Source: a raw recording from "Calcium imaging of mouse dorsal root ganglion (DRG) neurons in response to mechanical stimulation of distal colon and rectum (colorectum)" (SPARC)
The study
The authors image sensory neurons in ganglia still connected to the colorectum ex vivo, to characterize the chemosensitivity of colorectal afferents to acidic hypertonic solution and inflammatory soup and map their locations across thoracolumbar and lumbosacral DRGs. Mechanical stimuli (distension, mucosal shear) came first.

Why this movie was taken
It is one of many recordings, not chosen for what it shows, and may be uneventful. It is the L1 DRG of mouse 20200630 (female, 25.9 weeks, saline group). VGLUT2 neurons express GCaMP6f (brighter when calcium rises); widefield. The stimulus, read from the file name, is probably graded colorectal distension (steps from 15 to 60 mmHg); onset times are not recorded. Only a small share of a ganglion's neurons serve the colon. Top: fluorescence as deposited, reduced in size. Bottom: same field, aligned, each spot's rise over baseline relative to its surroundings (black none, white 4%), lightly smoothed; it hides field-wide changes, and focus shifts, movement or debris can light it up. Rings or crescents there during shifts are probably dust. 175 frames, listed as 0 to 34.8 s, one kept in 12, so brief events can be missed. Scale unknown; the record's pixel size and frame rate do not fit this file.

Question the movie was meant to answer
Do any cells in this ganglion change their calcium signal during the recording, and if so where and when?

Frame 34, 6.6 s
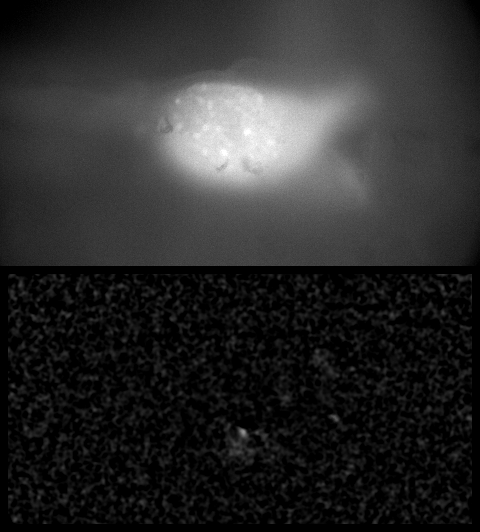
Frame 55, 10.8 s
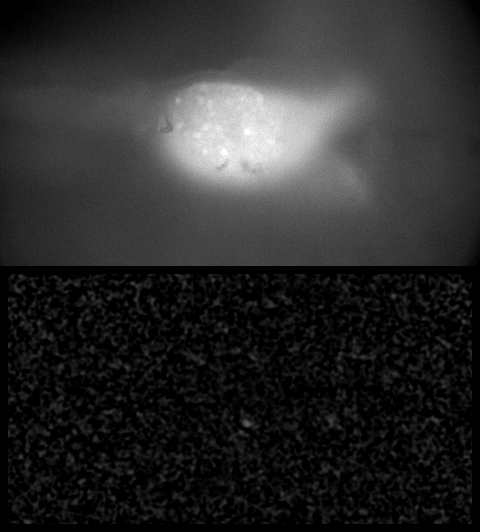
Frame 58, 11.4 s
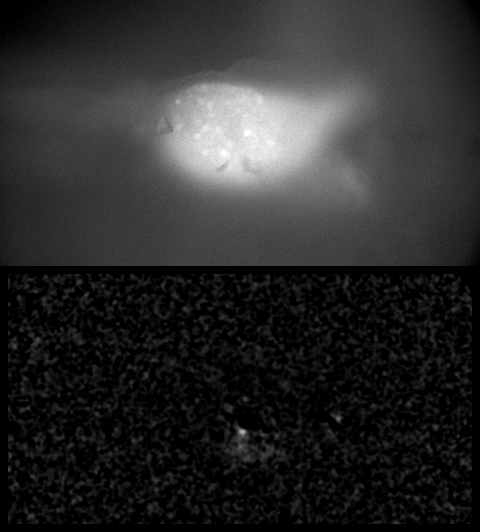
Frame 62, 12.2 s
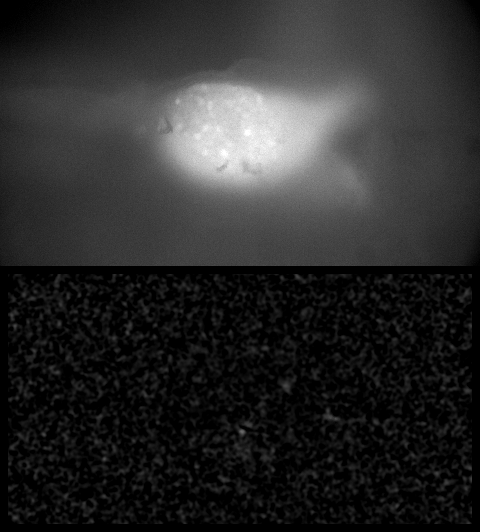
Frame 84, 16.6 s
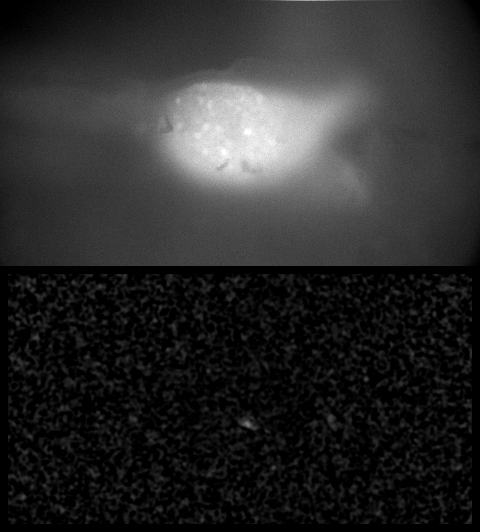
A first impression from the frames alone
One sensory neuron, probably below focus, rises repeatedly at a single site. Seen: a compact, soma-sized spot returns to the same place within a fraction of a soma, clearest near 5.6, 14.4 and 24.8 s and weaker near 8.8, 26.0 and 33.0 s. Each rise is about 1 to 1.5% or less, lasts about a second, and comes and goes while the resolved somata are still. Known: spike bursts load the soma with calcium, and GCaMP6f then fades over about a second. Inference: one VGLUT2 neuron fires intermittently. Out-of-focus glow would dilute a larger true signal. It is the only site in the ganglion that behaves like a cell.

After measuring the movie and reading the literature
One blurred sensory neuron keeps firing on and off
A single nerve cell that looks out of focus in a mouse sensory ganglion brightens about seven times in 35 seconds, and a spot at the same place does so more sharply and more often in a second recording of that ganglion, with no demonstrated match to stretching of the gut.

What cannot be tested comes first. There is no stimulus clock, spike recording, nerve block or full-rate file here, so the cause of these rises, and whether the cell serves the colon, are unknown. One test came out weak: in this movie alone the rises are not clearly faster than the falls.

When a sensory neuron fires, calcium enters its cell body and GCaMP6f brightens, then fades over about a second (established knowledge). The first reader saw a faint spot behaving this way where no soma is resolved. It is real. In the fluorescence as deposited it rises 1.5 to 2.5% at 5.6, 8.8, 13.6-14.4, 24.8 and 33.0 s. It makes 6 to 9 events depending on threshold, and 0 of 258 control sites match it at any threshold. Its trace is unrelated to movement, debris or overall light. Smoothing did not create it: interleaved raw pixels agree (r=0.62).

The best evidence is a second run of the same ganglion. Corrected for a 2-pixel offset, an active spot sits within half a pixel of this one. It makes 17 events, with a one-frame rise and sub-second decay, an asymmetry no control matches. The runs are distinct: one shared run would correlate at 0.74 or more, against 0.21. The spot is narrower there, 5.6 against 7.5 pixels, which suggests that the main movie sees it defocused, though extra movement may contribute. Below or above focus is untested.

Is it a response to distension? Tissue steps suggest four 5-s periods, as published. The cell is active before the first and after the last, and quiet through the third. Tests for more signal during distension give p=0.06 and 0.19; they would catch a 0.5% response 99% of the time but a 0.3% one only 65%. Modulation by pressure changes has support (joint p=0.017; 7 of 7 events within 0.6 s of an event in the other run, p=0.03) and contradiction (onset counts at chance; 4 of 7 at 0.4 s, p=0.49, and 1 of 7 at 0.2 s). Mostly ongoing activity is favoured, at about 70%.

'The only site' needs narrowing: a second neuron is active in the companion run and shows no excess here.

The source paper's text treats evoked responses, and a search found no mention of spontaneous activity. The nearest paper opened, PMC11017743, reports spontaneous transients in about 10% of DRG neurons in control mice in vivo. What remains is one ex vivo L1 example, n=1 cell in two runs, and a caution that an event during distension may not be a response to it.

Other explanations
1) Motion, focus, dust: about 4%. Against: near-zero correlations, same tissue spot in two runs offset by 2 px, kinetics in the companion. For: other spots here do light up with motion.
2) Noise or picked site: <1%; 0 of 258 controls in each movie.
3) Distension-evoked afferent, about 15%. Four roughly 5-s windows inferred from tissue steps near 4.8, 9.8, 11.2, 16.2, 17.7, 22.7, 24.2, 29.2 s, fitting the published 5-s steps. Window means 0.55, 0.30, -0.37, 0.39%; on-minus-off p=0.06 here, 0.19 in the companion. Power: a planted 0.5% on-response is found 99% of the time, 0.3% only 65%, 0.2% 36%. So a sustained response of 0.5% or more is unlikely, a smaller one is not excluded. In the companion only some steps are measurable (about 5.0, 9.8, 11.3, 22.8 s), so its windows are assumed.
4) Ongoing activity modulated by pressure changes, about 15%. For: transition response p=0.03 in the companion, joint p=0.017, cross-run r p=0.03; 7 of 7 main events lie within 0.6 s of a companion event, p=0.03. Against: transition response p=0.11 here; onset counts 2 vs 1.2 (p=0.40) and 4 vs 3.0 (p=0.37); coincidence 4 of 7 at 0.4 s (p=0.49), 1 of 7 at 0.2 s (p=0.93); best-lag r p=0.06. Post hoc, uncorrected.
5) Satellite glia or other cell, about 3%: genotype and decay argue against.

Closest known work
Nearest: PMC11017743 (opened in passages): spontaneously active DRG neurons by GCaMP6s in vivo, about 10% of L4 neurons in control mice and about 32% after CFA. Same: ongoing irregular calcium transients in DRG somata, controls included. Differs: in vivo, L4, limb inflammation, lidocaine test of origin. Left as new: one example in an ex vivo L1 ganglion of a saline-group mouse, present in two runs; no new principle.
PMC6513768 (opened in passages): closely related ex vivo preparation, GCaMP6f transients matched to single spikes, planes 50 um apart; evoked, lumbosacral; passages found for 'spontaneous' and 'ongoing' reported none.
PMC7991386 (opened, source): same type of rig and ganglia, evoked only.
PMC3791392 (opened in passages): ongoing calcium discharge in mouse rectal spinal afferent endings under maintained stretch; endings, not somata.

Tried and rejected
Processing as the cause: the bottom panel is smoothed, aligned and normalised, so it could create or stretch a spot. It did not create this one: the rises are in the unprocessed top panel before alignment, and odd and even raw pixels agree at r=0.62. Keeping 1 frame in 12 can hide or alias fast spikes, so event counts are lower bounds on firing and spike shape is untested; the inset smoothing limits apply to the processed panel only. Size reduction averages pixels but cannot place the same spot in two runs.
Same-run hypothesis for the two files: rejected (r 0.21 against at least 0.74). Global-light synchronisation: no peak. Static soma at the site: none. 'Only site that behaves like a cell': holds as 0 of 258 controls in this movie, with excluded debris zones unsearched; false for the ganglion, as a second cell is active in the companion (SD 1.32%) and shows no excess here (SD 0.34%, control median 0.33%).

